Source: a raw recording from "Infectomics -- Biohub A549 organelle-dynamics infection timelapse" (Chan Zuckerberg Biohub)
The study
Live A549 human lung adenocarcinoma cells carrying fluorescent reporters are imaged over time on Mantis, a combined label-free and light-sheet microscope, under three conditions: uninfected (well B2), dengue virus at MOI 5 (B3) and Zika virus at MOI 5 (B4), with 81 fields each. The collection allows organelle and cell dynamics to be compared between conditions.

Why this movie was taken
It is one field of the dengue well, not chosen for what it shows, and may be uneventful. Left panel: fluorescence, green = CAAX-mScarlet (plasma membrane), magenta = H2B-IFP (nucleus). Right panel: label-free phase of the same field, one plane. 0.260 µm per pixel; 11 frames, 120 min apart, from 5 h to 25 h after infection (taking the archive's 'hours post perturbation' as the first frame). No channel reports which cells are infected. Fluorescence is a projection that may not span the cells' whole depth, shown at gamma 0.7 with fixed contrast; the brightest parts can saturate. Bleaching, drift and focus are not corrected. Fields of one well can overlap, so they are not independent replicates.

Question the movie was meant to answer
What, if anything, changes in the shape, number, membrane and nuclei of cells in a dengue-exposed well over this period, and does it differ from uninfected wells?

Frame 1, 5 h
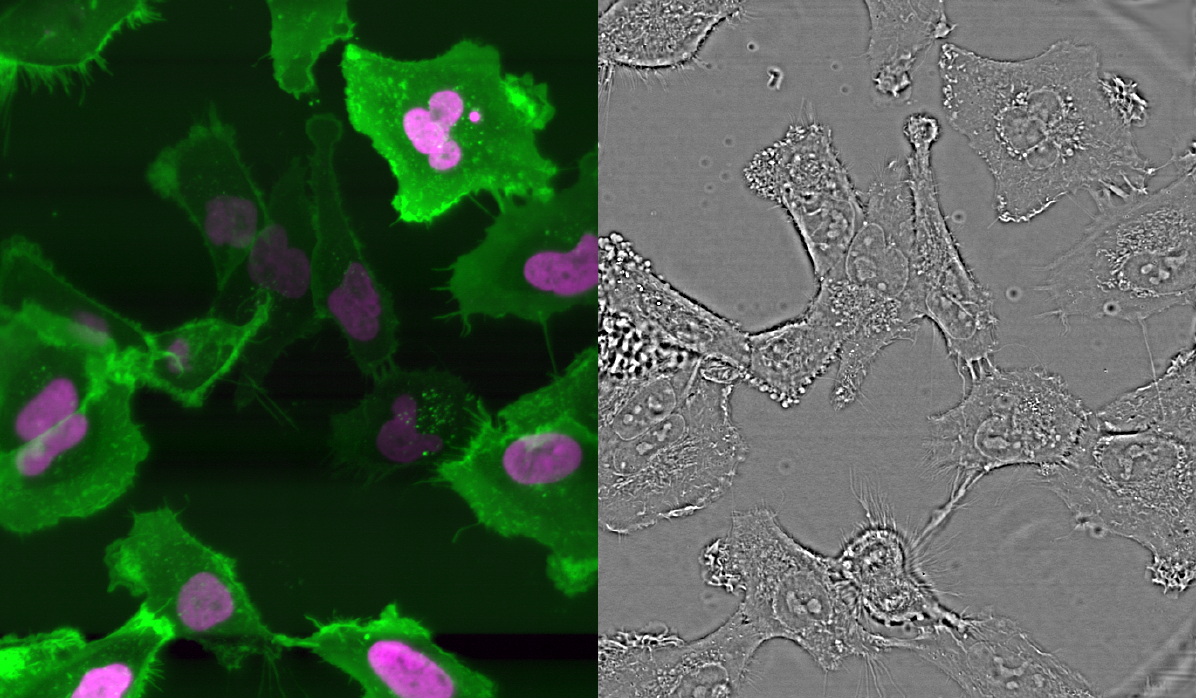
These A549 cells are migratory lung-cancer epithelial cells, sparse enough to crawl and spread individually. CAAX-mScarlet, held by a lipid anchor on the inner face of the plasma membrane, reports edges, folds and some internal vesicles; H2B-IFP reports chromatin. Dengue virus is known from other work to enter by endocytosis, fuse from acidified endosomes and replicate on remodelled ER membranes in the cytoplasm, with new virions typically released from about half a day onward. At 5 h, infected cells would probably be at entry or early translation and replication, which neither marker detects.

The cells look viable and adherent: they hold broad, flat lamellae, with CAAX concentrated in ruffles and thin fibres, either filopodia or retraction fibres left by a withdrawing edge. Most labelled nuclei have smooth chromatin and clear nucleoli in phase, and none shows mitotic condensation. One nearly unlabelled cell is thick and made of two rounded halves ringed by retraction fibres in phase, probably a pair late in division; without H2B its chromosomes cannot be scored. One brightly labelled cell already has a lobed nucleus and a separate H2B body about 3 µm across, probably a micronucleus; such chromosome-segregation defects are common in cancer lines and cannot be assigned to virus. A dim cell carries clustered CAAX puncta beside its nucleus, probably endosomes. Reporter levels vary widely, so dimness is not a sign of infection.

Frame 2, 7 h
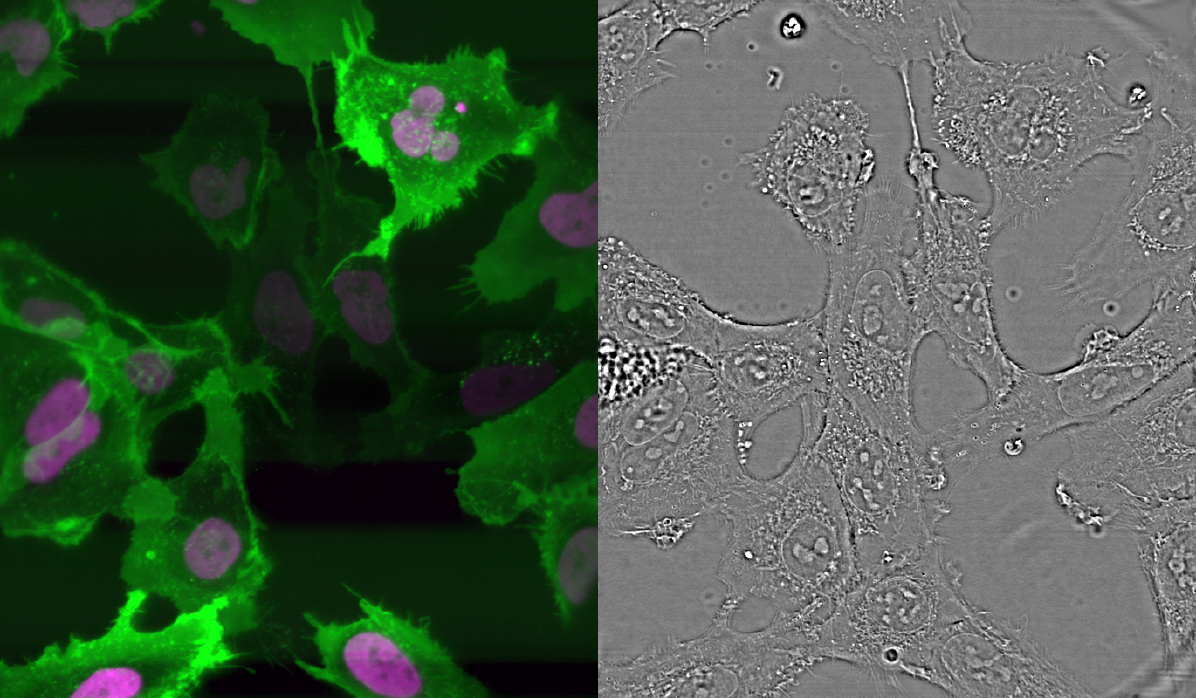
The cells are migrating and spreading into contact, joining into a loose network with open gaps between neighbours. The brightly labelled cell has drawn its lower side into a narrow, CAAX-rich process that reaches a dim neighbour. It keeps its lobed nucleus and separate H2B body, so that defect persists.

Nuclear shape elsewhere is changeable: the puncta-bearing cell flattens beside its neighbour as its lobed nucleus becomes a smooth oval, while the compact dim cell near the top gains a nuclear arm. Forces from the cytoskeleton and cell shape probably drive both changes. The puncta persist beside the nucleus, consistent with endosomes.

The thick, two-lobed, nearly unlabelled cell has been replaced by two flat, unlabelled cells with clear nucleoli in and near its place. They are probably its daughters respreading after division, although the two-hour gap still allows one to have crawled in. H2B dims in most nuclei; fields of the uninfected well dim over the same interval, so this is probably bleaching rather than a chromatin change. Nothing here is clearly viral injury.

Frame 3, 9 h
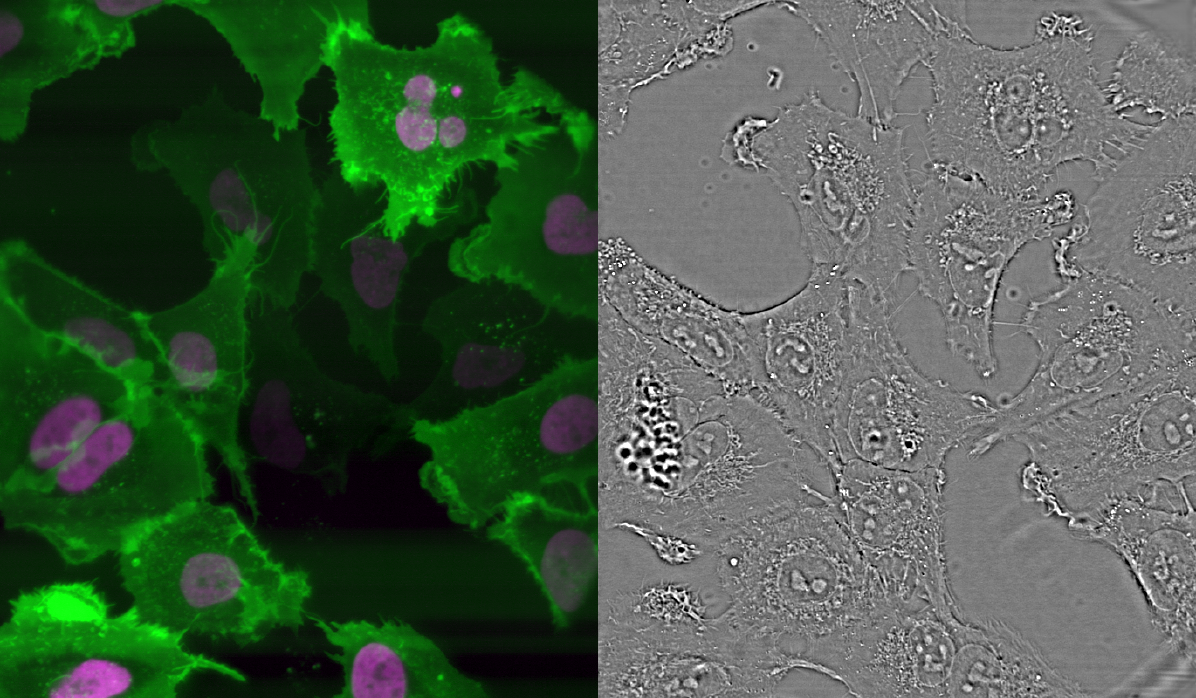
The cells are exchanging neighbours: they break narrow bridges and refill gaps by spreading. The long-armed cell below the two cells with abutting bright nuclei withdraws its upper arm and becomes compact, while the lower of those two cells and its small neighbour spread into the vacated gap. This is ordinary protrusion and tail retraction, probably driven by actin assembly and myosin pulling against adhesions. The brightest cell has likewise drawn in the process that reached its dim neighbour, and one of its nuclear lobes now stands apart, joined by only a thin H2B thread; the small H2B body persists.

At the lower edge, a cell's CAAX-rich bridges have gone and an intense patch without H2B has appeared, probably piled-up membrane in a recoiled process. The compact dim cell has flattened and its nucleus has lengthened.

A cluster of refractile bodies, at the edge of the field since 5 h, now lies over one of the abutting nuclei, so overlying debris is likelier than new vacuoles. No cell is in mitosis or visibly dying, and nothing separates infection from normal motility.

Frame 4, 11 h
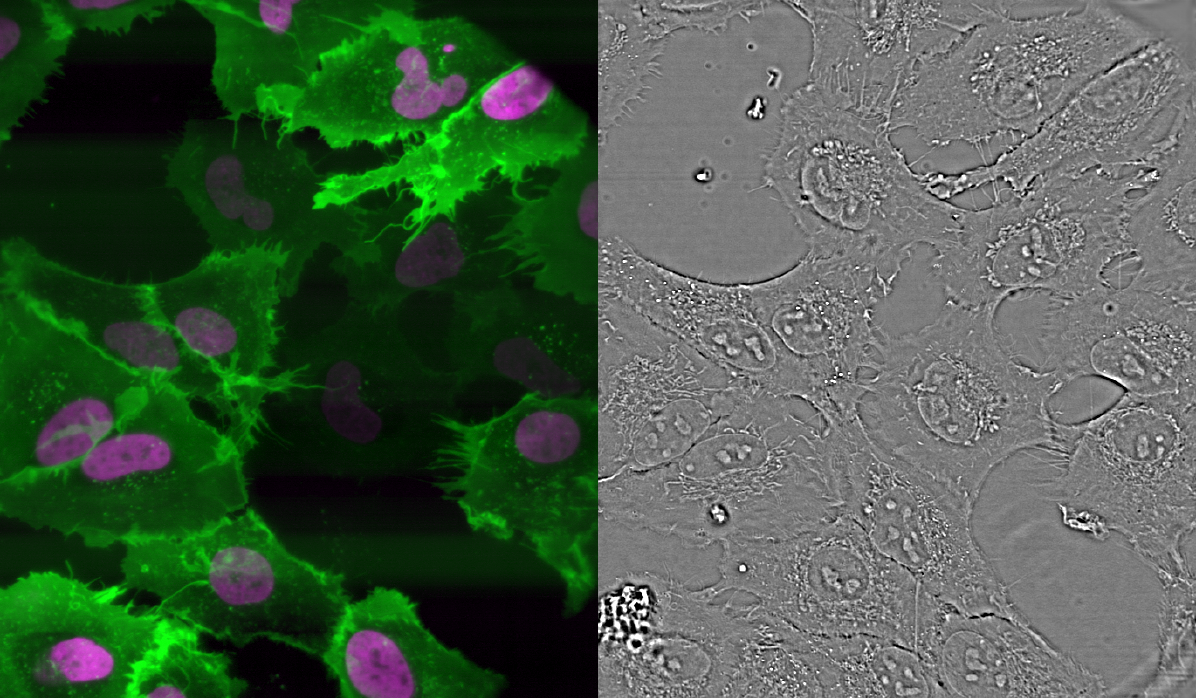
The cells are closing gaps by migration and spreading. A strongly labelled cell has come in from the upper right and sends a CAAX-rich process beneath the lobed-nucleus cell, ending in branched filopodia or retraction fibres. The visible count therefore rises here by crawling, not division. The lobed-nucleus cell extends sideways, and the side lobe that stood apart at 9 h touches the main nuclear mass again, so the gap between them opens and closes without the lobe being lost. Its small H2B body persists.

The dim cell below has pulled in its tail and flattened, a typical release of rear adhesions. The cell beside the abutting bright nuclei replaces its narrow upper arm with a broad, fringed lamella. The neighbouring dim cell's nucleus is now clearly constricted into two lobes, possibly by cytoskeletal squeezing.

The refractile cluster has left the bright nucleus, and a similar one lies over a lower-left cell, which supports drifting debris. No mitosis or death is evident, and nothing points specifically to dengue.

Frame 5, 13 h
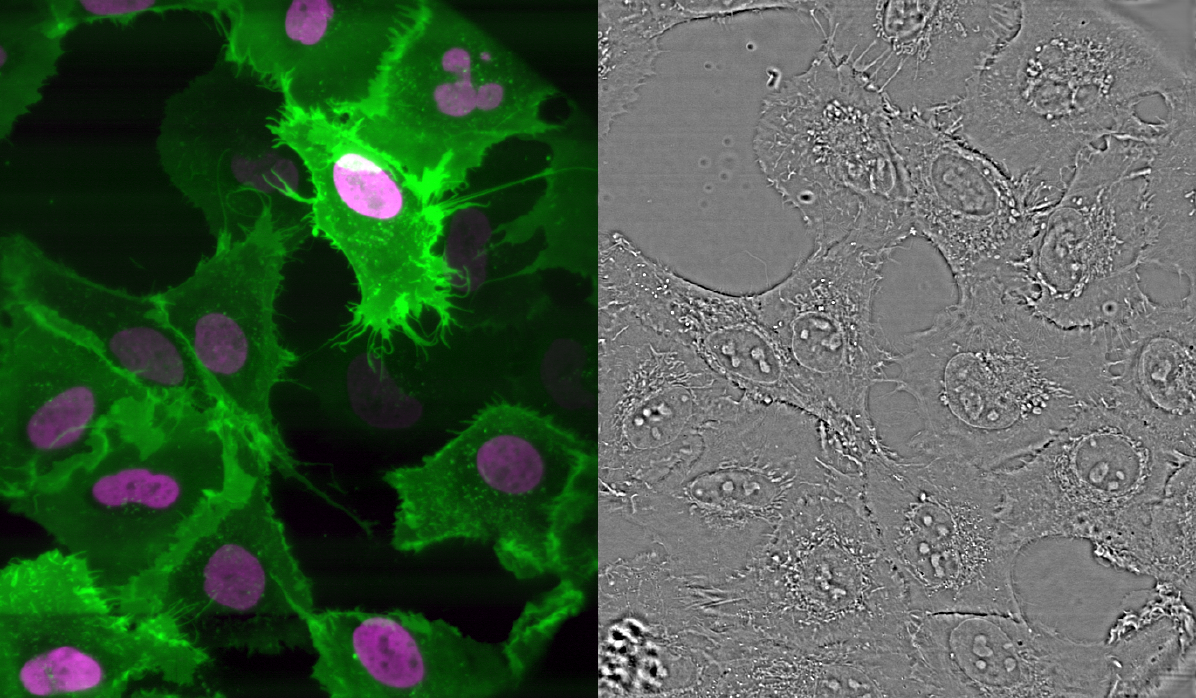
A strongly labelled A549 cell is crawling rapidly between its neighbours: the cell that entered at 11 h has carried its nucleus about 45 µm, over two nuclear lengths, into the group. Straight CAAX-rich fibres stretch back along its route and are probably retraction fibres, membrane tethers left on old adhesions. Curled projections at the opposite end are more likely filopodia. The cap where both signals coincide on its nucleus is probably overlapping membrane rather than condensed chromatin, because the nucleus looks ordinary in phase.

Nuclei beside it change shape: the two-lobed one becomes shorter and the other dim one longer. Crowding may press on them, though each cell's own cytoskeleton could do the same.

The two abutting bright nuclei have moved apart as their cells separate, with CAAX-rich membrane between them. The lower one is now pinched at its middle but lacks mitotic condensation.

The lobed nucleus persists, but its small H2B body has dimmed to about half, far more than the nucleus itself. It may be leaving the imaged depth or losing chromatin. No death or dengue-specific change is visible.

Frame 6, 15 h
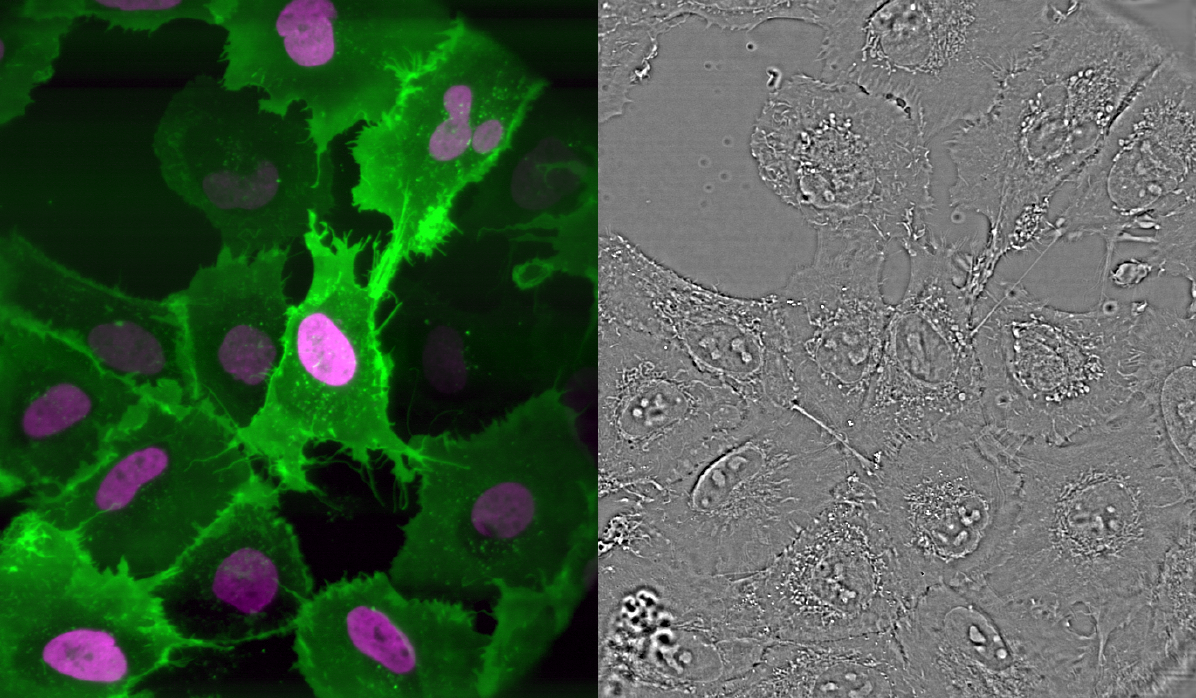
The strongly labelled cell is still crawling fast, carrying its nucleus roughly another two nuclear lengths into the group. Its leading side now spreads over or against the cells below as a broad, forked lamella, while concave sides and a ragged upper end suggest a rear being pulled off its adhesions. The overlapping cap on its nucleus has vanished and the chromatin looks ordinary, supporting overlapping membrane at 13 h.

The lobed-nucleus cell has polarised: it withdraws into a narrow, CAAX-rich, fibre-filled tail that still reaches the migrating cell. Its side lobe again stands slightly apart from the main nuclear mass. The small H2B body, already fading at 13 h, is no longer visible; it may be hidden behind the nucleus, out of the imaged depth, or lost.

The dim cell on the other side has rounded its outline, and its two-lobed nucleus is now a crescent. The ruffled cell at lower right flattens, and the gap beneath it closes, so spreading remains vigorous. No mitosis or death is visible, and this motility is not evidence for or against infection.

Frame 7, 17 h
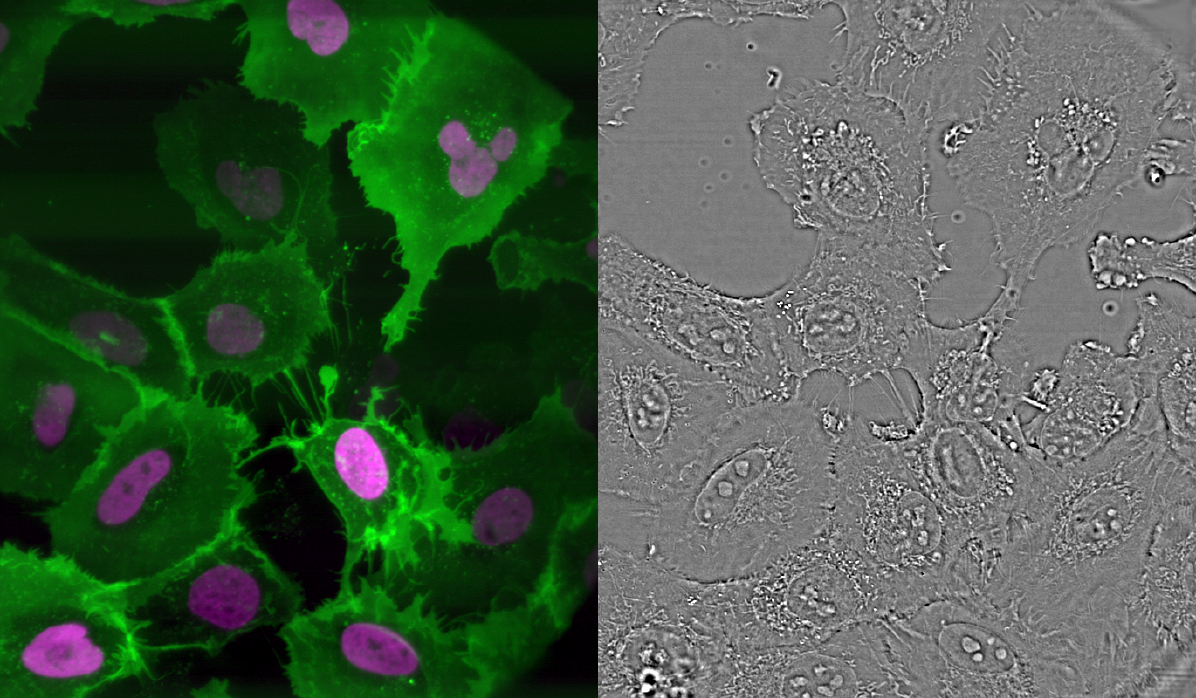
The strongly labelled cell releases its rear and crawls on, moving its nucleus about 30 µm, or one and a half nuclear lengths, toward the lower cells. This confirms its direction: the ragged upper end has become a narrow stalk with a swollen tip, fine CAAX-rich strands span the gap to its former left-hand neighbour, and new membrane folds spread over or against the lower-right cell. The puncta along its old path are probably membrane left on retraction fibres. The left-hand neighbour moves up and broadens into part of the vacated space.

The lobed-nucleus cell has let go too, shortening its tail and spreading sideways as the dim cell beside it leaves view. Its side lobe remains distinct, tied to the rest by a thin H2B thread.

Two compact, barely labelled cells now occupy the region where one such cell lay flat. That cell probably divided: the nucleus away from the migrating cell is little more than half the area of the flat cell's at 13 h and carries about half its H2B. No mitotic figure was caught, so one may instead have crawled in. Nothing is visibly dying, and these changes are not specific to dengue.

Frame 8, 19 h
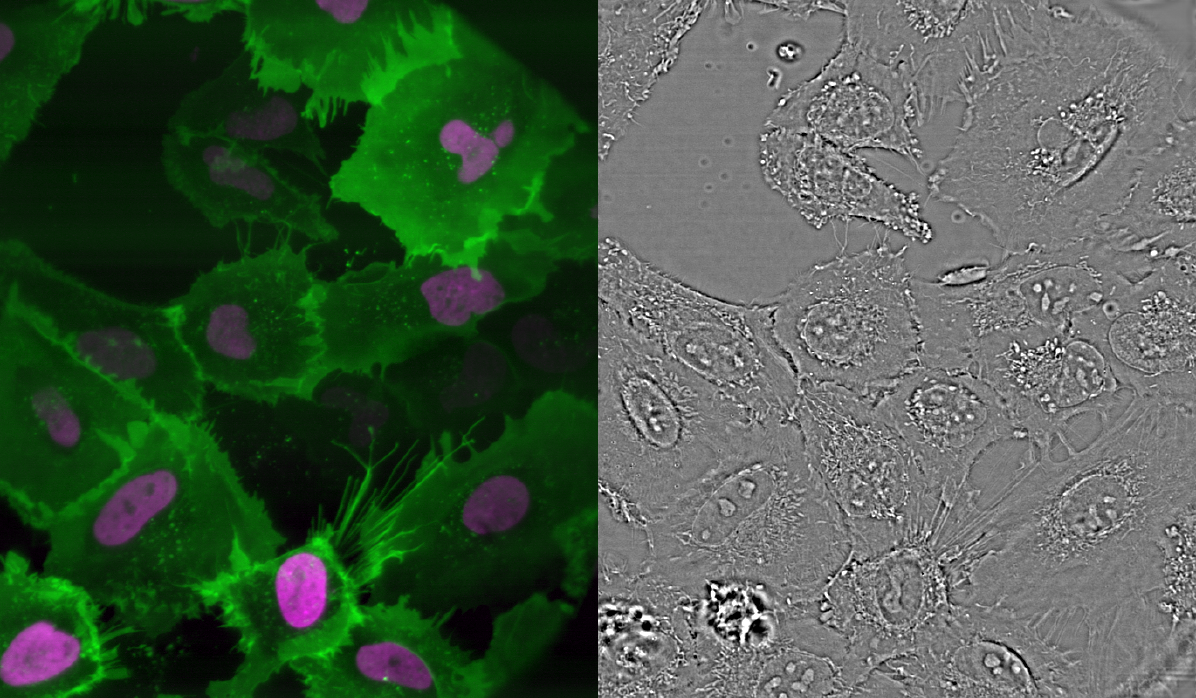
The dim cell with the crescent nucleus has probably divided: two smaller cells lie in its place, each with an elongated nucleus of about two-thirds the parent's area and roughly 0.6 of its H2B, and a clear boundary between them. No mitotic figure was caught, but no similar cell stood nearby at 17 h. If so, this cell could still complete mitosis; its infection status is unknown.

The strongly labelled cell crawls another two nuclear lengths toward the lower edge. CAAX-rich retraction fibres, some branched, fan back to where it stood, marking adhesions its rear has not released. Another labelled cell enters from the right and spreads beneath the lobed-nucleus cell, which has pulled in its tail. The newcomer meets the left-hand neighbour, closing that gap.

The labelled cell formerly beside the migrating cell's destination has vanished. Its nucleus had shifted by no more than about 7 µm per interval since 11 h and would have had to travel some 30 µm to leave the field. Detachment or death is therefore a serious possibility, though a sudden crawl out of view or rounding out of the imaged depth is not excluded. A mottled, refractile body without H2B signal appears nearby, but it may be drifting debris, so this is not evidence of dengue injury.

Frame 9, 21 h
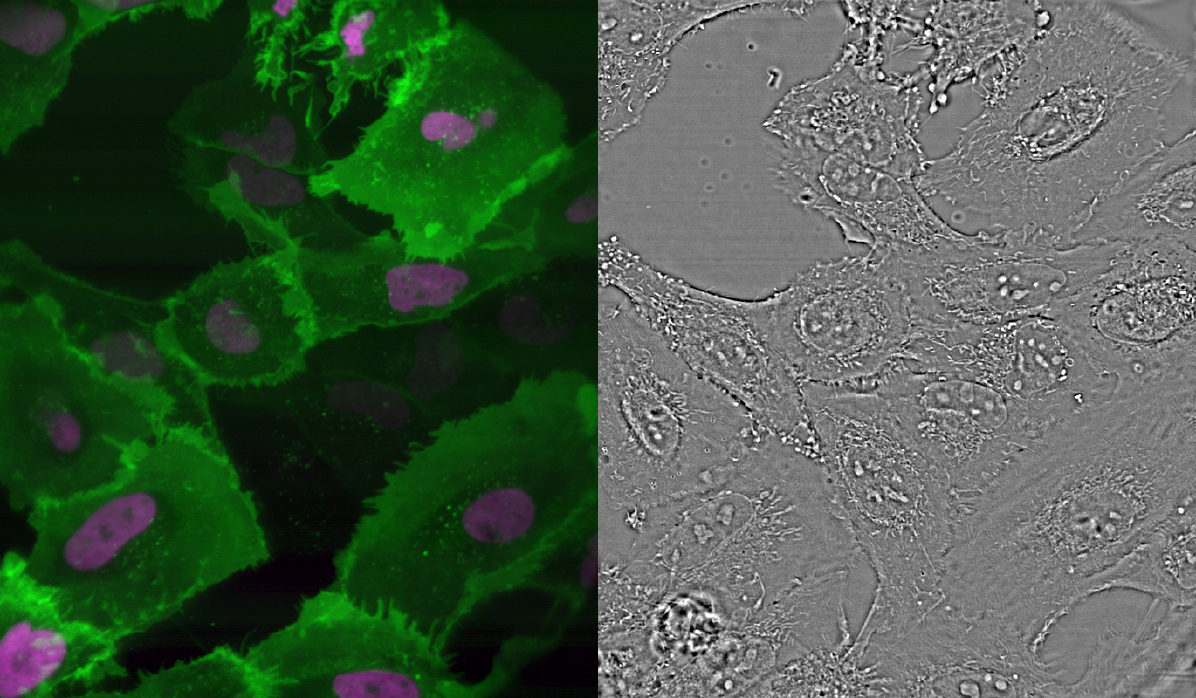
At the top edge, a labelled cell is probably finishing mitosis. Its broad lamella has pulled in, leaving branched CAAX-rich fibres, and two compact, irregular, brighter H2B masses lie where part of one smooth nucleus showed at 19 h. Refractile beads along the margin in phase could be the cortical blebs common during cytokinesis. Apoptosis, with condensed chromatin and blebbing, remains possible; two daughters respreading would favour division.

The strongly labelled migrating cell has probably crawled out past the lower edge, given its speed and direction. The cells around it fill part of its space: the lower cell spreads a fringed lamella upward and a barely labelled neighbour stretches down.

The lobed nucleus is now a compact oval with one small H2B body at its side. This body lies where the side lobe was, and it is larger and dimmer than the bright speck seen up to 13 h, so it is the side lobe, tilted or shrunken, while the presumed micronucleus remains out of sight. The two dim cells remain paired as the lower one spreads. The mottled body has shifted over a flat cell, favouring debris. None of this identifies a dengue effect.

